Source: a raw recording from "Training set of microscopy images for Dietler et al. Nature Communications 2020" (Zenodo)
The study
The authors gathered phase-contrast images of live budding yeast (Saccharomyces cerevisiae, W303 background) to train YeaZ, a neural network that segments yeast cells. Per the paper, cells grew in CellASIC microfluidic chips in synthetic complete medium with glucose, galactose or raffinose and were imaged with a 60x objective. The collection includes normally growing, cell-cycle-arrested mutant and DNA-damaged cells.

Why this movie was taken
It is one of many training recordings, not a test of a particular hypothesis, and it has no designated control. Its genotype, sugar, treatment and any stimulus times are not recorded. There is one greyscale phase-contrast channel and no fluorescent marker; bright rims around cells are optical halos. The single panel is 800 x 800 pixels at about 0.108 µm per pixel (inferred, assuming no camera binning), and is inferred to be a crop of a larger image. There are 18 frames in stored order, inferred to be time order; the frame interval, its evenness and the real start and end times are unknown. Contrast is fixed throughout, with no registration, so stage drift is not corrected. Nobody selected this recording for an event, and it may be uneventful.
Question the movie can be used to answer: what, if anything, changes in the number, size, shape, budding, arrangement and internal appearance of the cells across the frames, and where in the field?

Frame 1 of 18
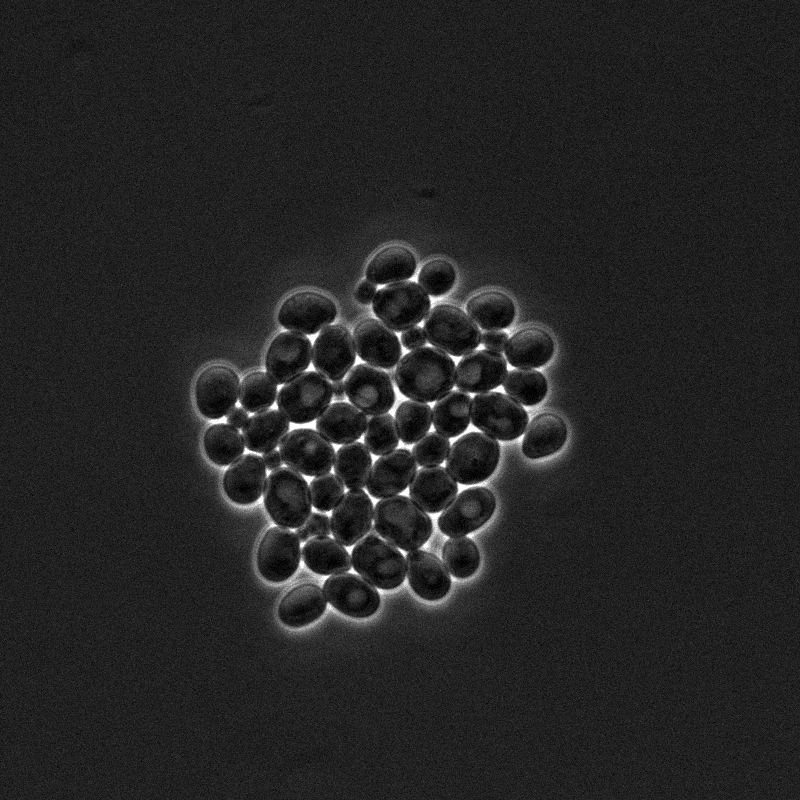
This is a microcolony of budding yeast, roughly fifty cell bodies pressed into a single layer and probably descended from one or a few founders. Each cell is a walled, turgid ellipsoid. In a normal cycle, passing Start in late G1 triggers Cdc42-polarised secretion at one cortical site, and the bud growing there takes up most of the new wall and volume until mitosis, cytokinesis and septum digestion free a smaller daughter. The daughter must then enlarge before budding itself. The movie can test whether this cycle is running, and whether growth, budding or vacuoles change; genotype, sugar and treatment are unknown.

The colony looks like an asynchronous, proliferating population. Small bodies about 2 µm across, probably young buds, sit against large cells about 6 µm long, alongside intermediate sizes that could be large buds or new daughters. No uniform large-budded or swollen shape suggests an arrest, though one frame cannot exclude it. Many larger cells hold a round, paler compartment, most likely the vacuole, whose dilute sap has a lower refractive index than the cytoplasm. Interior cells have flattened, polygonal contacts where neighbours crowd them, while rim cells stay rounded, with open space to expand into. No cell is obviously lysed.

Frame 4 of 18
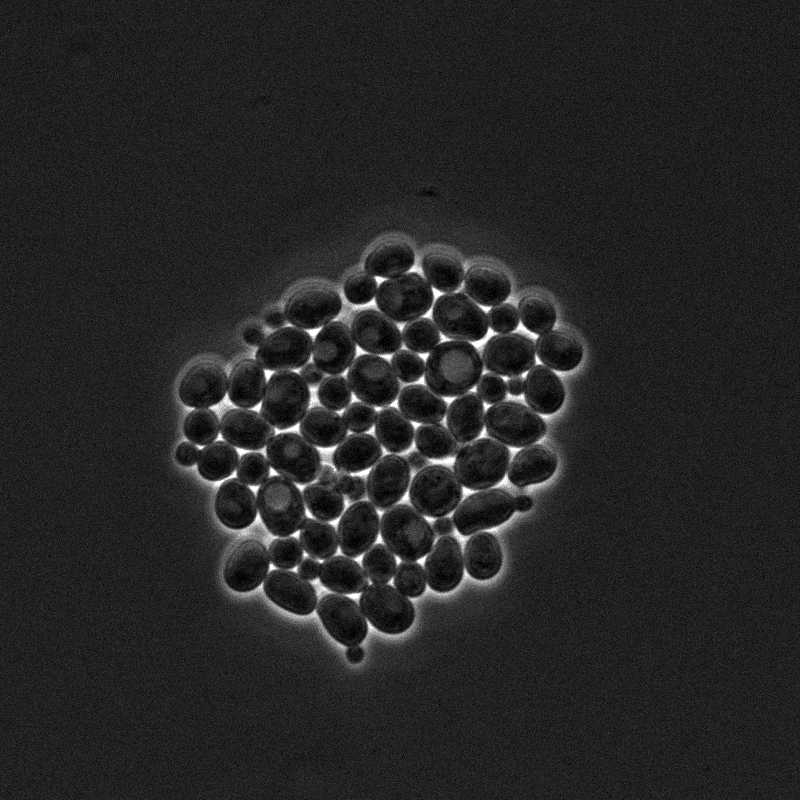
The colony is proliferating: cells are repeatedly passing Start and putting growth into buds, which supports the earlier reading of an asynchronous, cycling population. Countable bodies, buds included, rise from roughly fifty to about seventy. The bud beside the uppermost mother enlarges from about 2.4 to 3.6 µm, while a cell at the lower rim and an elongated cell at the lower-right edge each start a bud at one pole and bring it to about 2 µm. Two more buds grow into open space at the upper-left rim.

Buds also emerge and swell in gaps between interior cells, so crowding has not stopped growth there. Their expansion probably pushes neighbours outward, widening the colony from about 40 to 44 µm; cells also rearrange, closing the notch beside the uppermost group.

One large, unusually round interior cell already had a single main vacuole, just under 3 µm across. It changes outline from frame to frame and ends sharper-edged but little larger, so this is probably repositioning of one organelle, or a small focus shift, rather than fusion of many. Most mothers change little in size, consistent with bud-directed growth. Cytokinesis cannot be resolved here.

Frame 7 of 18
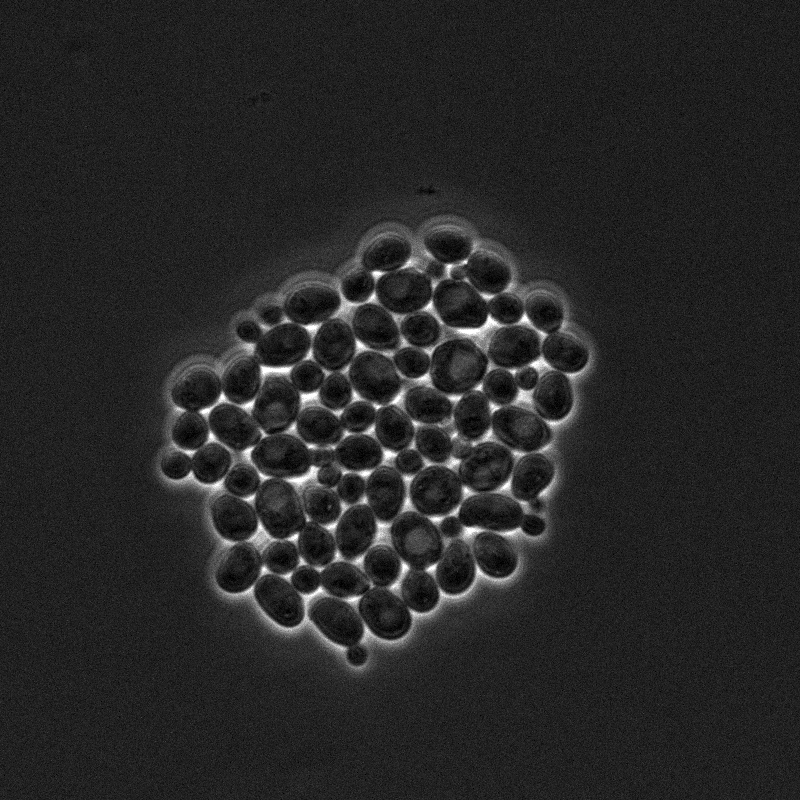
The colony now spends more on filling existing buds than on starting new ones. Only about four or five new bodies can be made out, so the count creeps from about seventy to 75 after the quick rise before, while the colony still widens to about 46 µm. Fewer mothers seem to have been ready to pass Start; mixed bud sizes still argue against an arrest. The right-rim cell makes one of the new buds at its lower end, just above the bud of the elongated cell, which grows from about 2 to 2.5 µm. An interior bud near the upper left grows from roughly 2.3 to 3.5 µm, while the lowest rim bud gains much less, so growth rates differ.

At the top, a rim cell moves outward about 2.5 µm and two small bodies, probably buds, appear beneath it. Its displacement begins before they are clear, so expansion of the underlying layer probably contributes.

Vacuoles look labile in some cells: a large right-hand interior cell goes from mottled to one clear compartment, then to several lobes, suggesting fusion and fission, though focus could contribute. The round cell instead keeps a single vacuole a little under 3 µm across, with a softer edge.

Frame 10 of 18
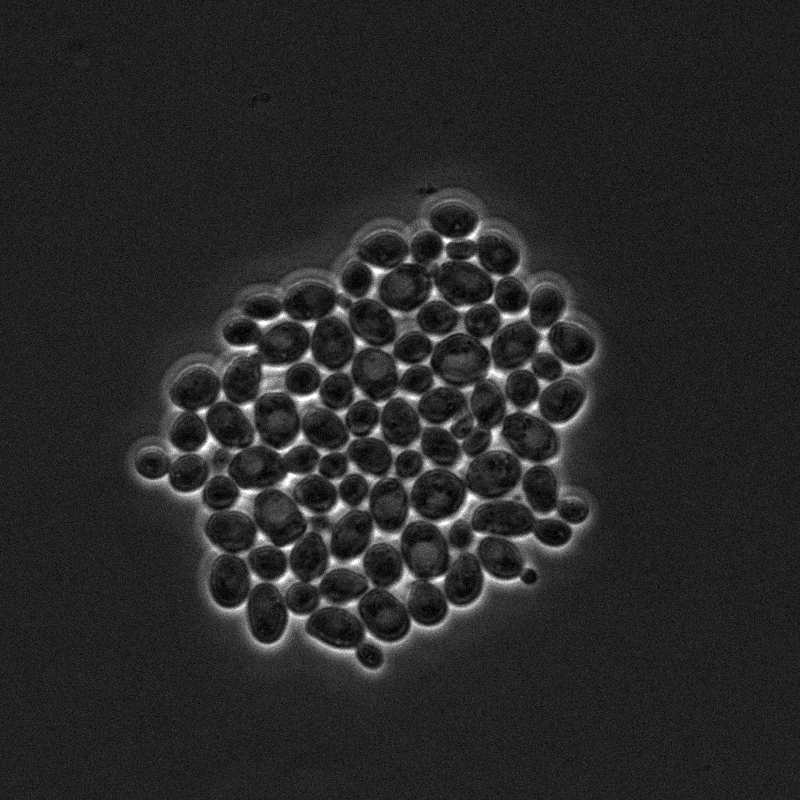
The cycle keeps running, and this interval catches bud emergence directly: a lower-right rim cell forms a tiny point at its outer pole, which rounds into a bud about 1.7 µm across. This fits Cdc42-directed secretion focused at one cortical site. Just above it, the elongated cell's bud lengthens from about 2.5 to 3.8 µm and the right-rim cell's bud grows from roughly 1.4 to 3.2 µm, while the mothers barely enlarge.

Growth inside the colony drives its spread. The two small bodies beneath the top cell enlarge to over 3 µm, one flattened between neighbours, and that cell moves outward another 2.7 µm, strengthening the idea that they help push it. On the left, a row of cells shifts outward and its end cell moves about 2 µm mostly in one step, as if sliding after pressure built up. Colony width reaches about 50 µm.

Vacuoles keep remodelling: the large right-hand interior cell becomes mottled again, though focus may contribute.

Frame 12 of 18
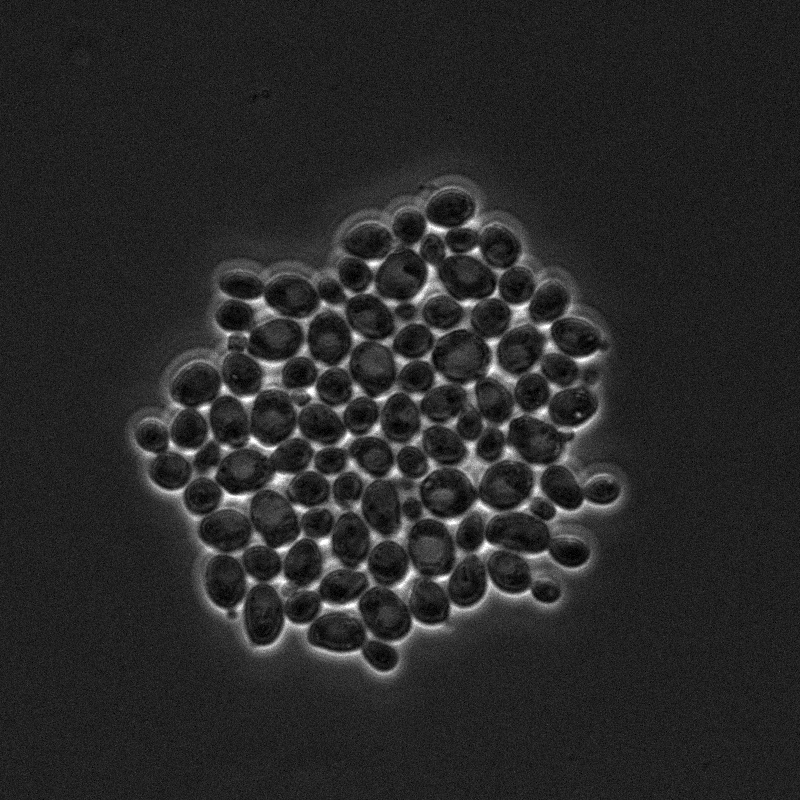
A fresh wave of cells starts budding, so commitment to the cycle continues even as older buds fill. Tiny projections appear on the upper right rim, on a large right-side mother and at the lower-left edge, and small bodies, probably buds, arise in several interior gaps. Countable bodies reach about ninety. Several starts this close together may reflect related mothers sharing similar timing, but other cells are at other stages.

Growth still goes mainly into buds: the lower-right cell's new bud swells from 1.7 to about 3 µm, while the elongated cell's older bud gains only about 0.5 µm.

New buds also act as wedges. One enlarges between the elongated cell and its right-rim neighbour as that neighbour's bud swings outward nearly 4 µm. Another, near the top, grows as a small adjacent cell shifts outward about 3 µm. Pushing is the likely cause.

The mottled right-hand interior cell regains a larger pale vacuole, compatible with renewed fusion or a focus change.

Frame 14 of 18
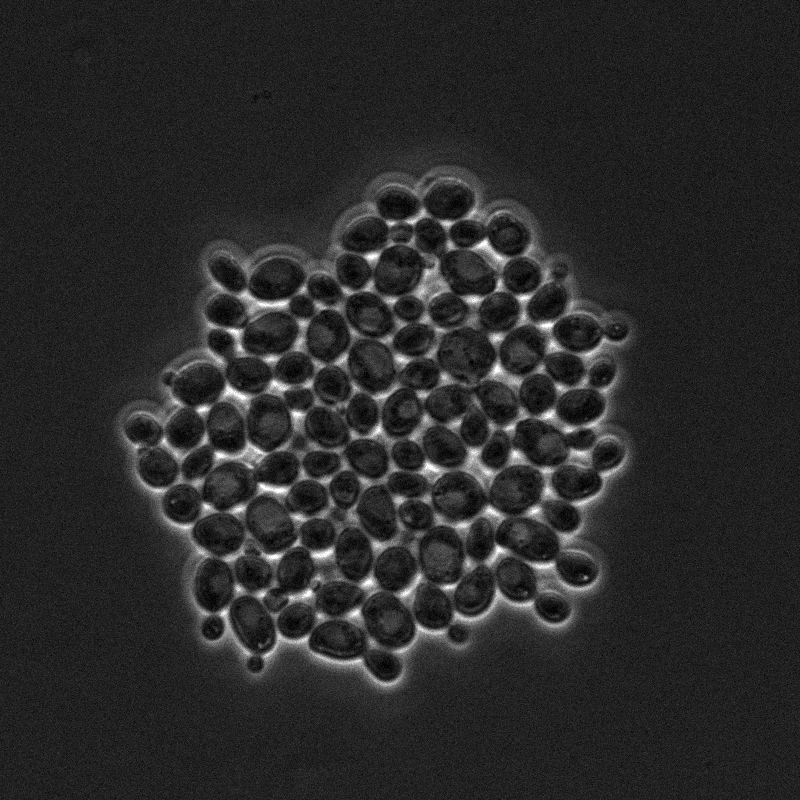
The budding wave advances: buds that had just emerged are now swelling, and more mothers have started. Around the rim, the projection on the upper-right cell becomes a bud about 2.5 µm across and the lower-left bud reaches about 2.4 µm, while two lower-edge cells bring fresh buds to about 2 µm. A left-rim cell then starts another. Countable bodies pass a hundred. Interior growth also continues, with one bud flattening to about 4 µm long in its gap.

The right-rim bud swings about 4 µm in one step, from its mother's end to her flank. Wedging by growing neighbours probably drives this, and so sharp a turn suggests cytokinesis has finished and the pair now pivots, although the septum is not visible. At the upper left, a cell similarly swivels outward.

The large, round interior cell, not the right-hand one followed before, loses its distinct vacuole: a broad pale zone becomes mottled just as a tiny projection, possibly its bud, appears at its lower side. This might reflect vacuole remodelling for inheritance, since vacuoles enter buds while these are still small (PMC8627559), but focus leaves that uncertain. The right-hand cell keeps a pale zone with darker spots.

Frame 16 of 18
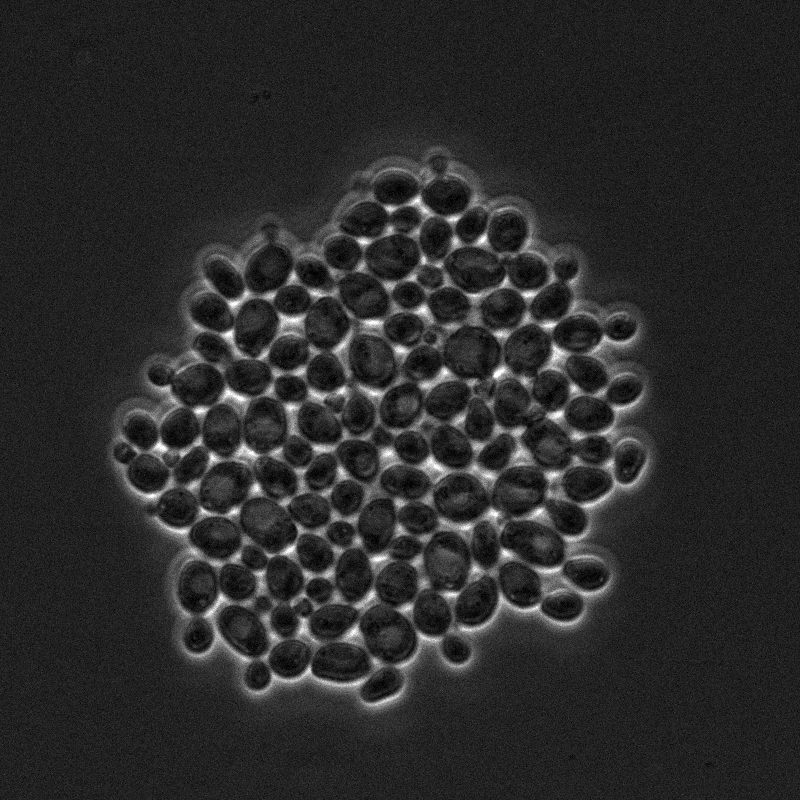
The budding wave spreads to more of the colony, and mothers that started earlier keep enlarging their buds, so both cell-cycle entry and bud growth remain active. Around the rim, the topmost right-hand cell, the large upper-left cell and a cell at the far left produce buds about 2 µm across. The older lower-edge buds grow from about 2 to 3 µm, and countable bodies reach nearly 120.

Interior growth is also filling spaces. A minute projection near the top becomes a bud about 2.5 µm wide, largely closing the gap there as neighbouring large cells reorient. The budding upper-left cell turns more upright, probably levered by adjacent growth. At the bottom, a large bud nearly 5 µm long turns its own long axis by about 60° and shifts about 2 µm outward, so it no longer points away from its mother. That suggests separation, though no septum is visible. The colony widens to about 57 µm.

The small body below the large, round interior cell reaches about 2 µm while that cell's vacuole looks more uniform. Re-fusion after inheritance is possible, but the bud's parentage and focus remain uncertain.

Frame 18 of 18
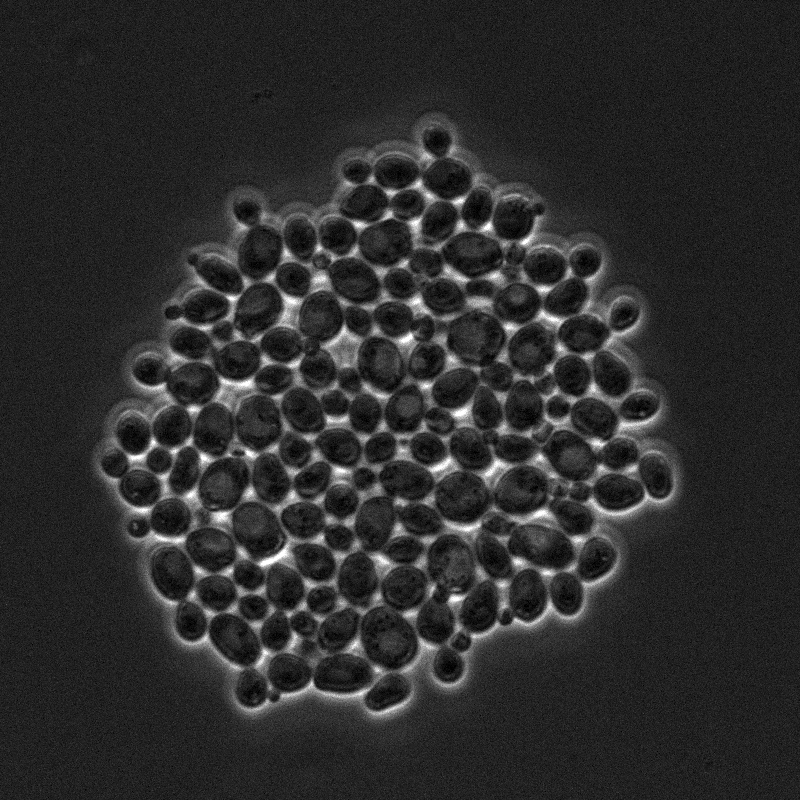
The colony finishes still proliferating, with its largest late rise in new bodies: countable bodies climb from nearly 120 to about 145, almost three times the start. Buds on the topmost right-hand and large upper-left cells grow from about 2 to over 3 µm. An upper-right rim cell forms a point that becomes a small bud, two upper-left rim cells do likewise, and small bodies, probably buds, appear in interior gaps.

The lower-right rim cell shows a mother completing one budding cycle and beginning the next. Her first bud, seen emerging in frame 8, swings from lying flat to nearly upright at her flank, and in the same frame she forms a new point that grows to about 1.5 µm. Rebudding implies that the earlier division has finished, so the pivot probably follows loosening of the old neck. Bud to bud took about nine frames.

Elsewhere on the lower edge, a small body arises where a mother meets a bud only four frames old. That is early for rebudding, so it may belong to the neighbouring cell.

The body below the large, round interior cell grows to over 3 µm and stays against her, making it more likely to be her bud. The colony widens to about 62 µm, and a gap opens among upper interior cells, so spreading locally outpaces filling. Sustained budding argues against a population-wide arrest.

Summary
This budding yeast microcolony grows by polarised division. A cell passing Start directs secretion to one cortical site, and the bud takes most of the new wall and volume while its mother changes little. That mechanism is known from other work; the movie shows its outcome.

In frame 1, about fifty bodies at mixed stages form one layer about 40 µm wide. They reach about seventy by frame 4, but only about 75 by frame 7, when existing buds mainly fill. Between frames 7 and 10, a lower-right rim cell forms a point that rounds into a bud, reaching about 3 µm by frame 12. Budding then picks up: a little over ninety bodies at frame 12, nearly 120 at 16 and about 145 at 18, across about 62 µm. The lower-right mother buds again in frame 17, just as her first daughter pivots to her flank, about nine frames after that daughter emerged.

Growth inside the layer probably pushes neighbours outward: cells slide, tilt and pivot, and some gaps close while others open. Vacuoles change appearance repeatedly. With no frame interval, none of this can be turned into rates per hour.

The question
The movie answers this clearly for number, budding and arrangement. Bodies increase about 2.8-fold and colony area about 2.5-fold (frames 1 to 18), counting buds and with some uncertainty in crowded areas. Buds emerge and enlarge throughout the colony, most plainly around the rim in frames 12, 14 and 18. Colony width grows by about half, with cells reorienting at the right rim (frames 12–14), the upper left, and the lower right (frame 17).

It answers only partly for size, shape and internal appearance. Buds swell and interior cells deform, while most mothers stay similar. Two large interior cells differ: the right-hand one's vacuole shifts repeatedly between mottled and clear, while the round one's stays single early and loses contrast by frame 14, when a projection appears below. Focus may contribute to both. Cytokinesis cannot be seen directly, though one mother's rebudding implies it; genotype and sugar cannot be determined. No lysis or population-wide arrest is evident.

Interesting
1. New bodies come unevenly: many in frames 1–4, few in 4–7, then a rise that is strongest in 16–18. Colony area grows more steadily, so an uneven frame interval alone is an unlikely explanation. Related mothers may share cycle timing. Confidence is moderate, because counts in crowded areas are uncertain. Lineage tracking with a bud-neck marker such as Cdc10-GFP, compared with randomised start times, would test this.

2. Many visible rim buds point into open space (frames 14 and 18). Outward buds could reflect pole choice, W303's reported *bud4* defect (Bud4 belongs to the haploid axial landmark, PMC10617600), or later rotation by crowding. Confidence in any bias is low, because rim buds are easier to see. Bud-scar staining and *BUD4* repair, in sparse and crowded colonies, would separate these.

3. The right-rim bud pivots sharply between frames 13 and 14, and the lower-right daughter between 16 and 17, the latter as her mother rebuds. This suggests that separation releases a mechanical hinge. The movements are clear; the cause is moderately likely. Imaging Myo1 and the septum, and delaying separation with *cts1* deletion, would test whether pivoting follows cytokinesis or septum digestion.

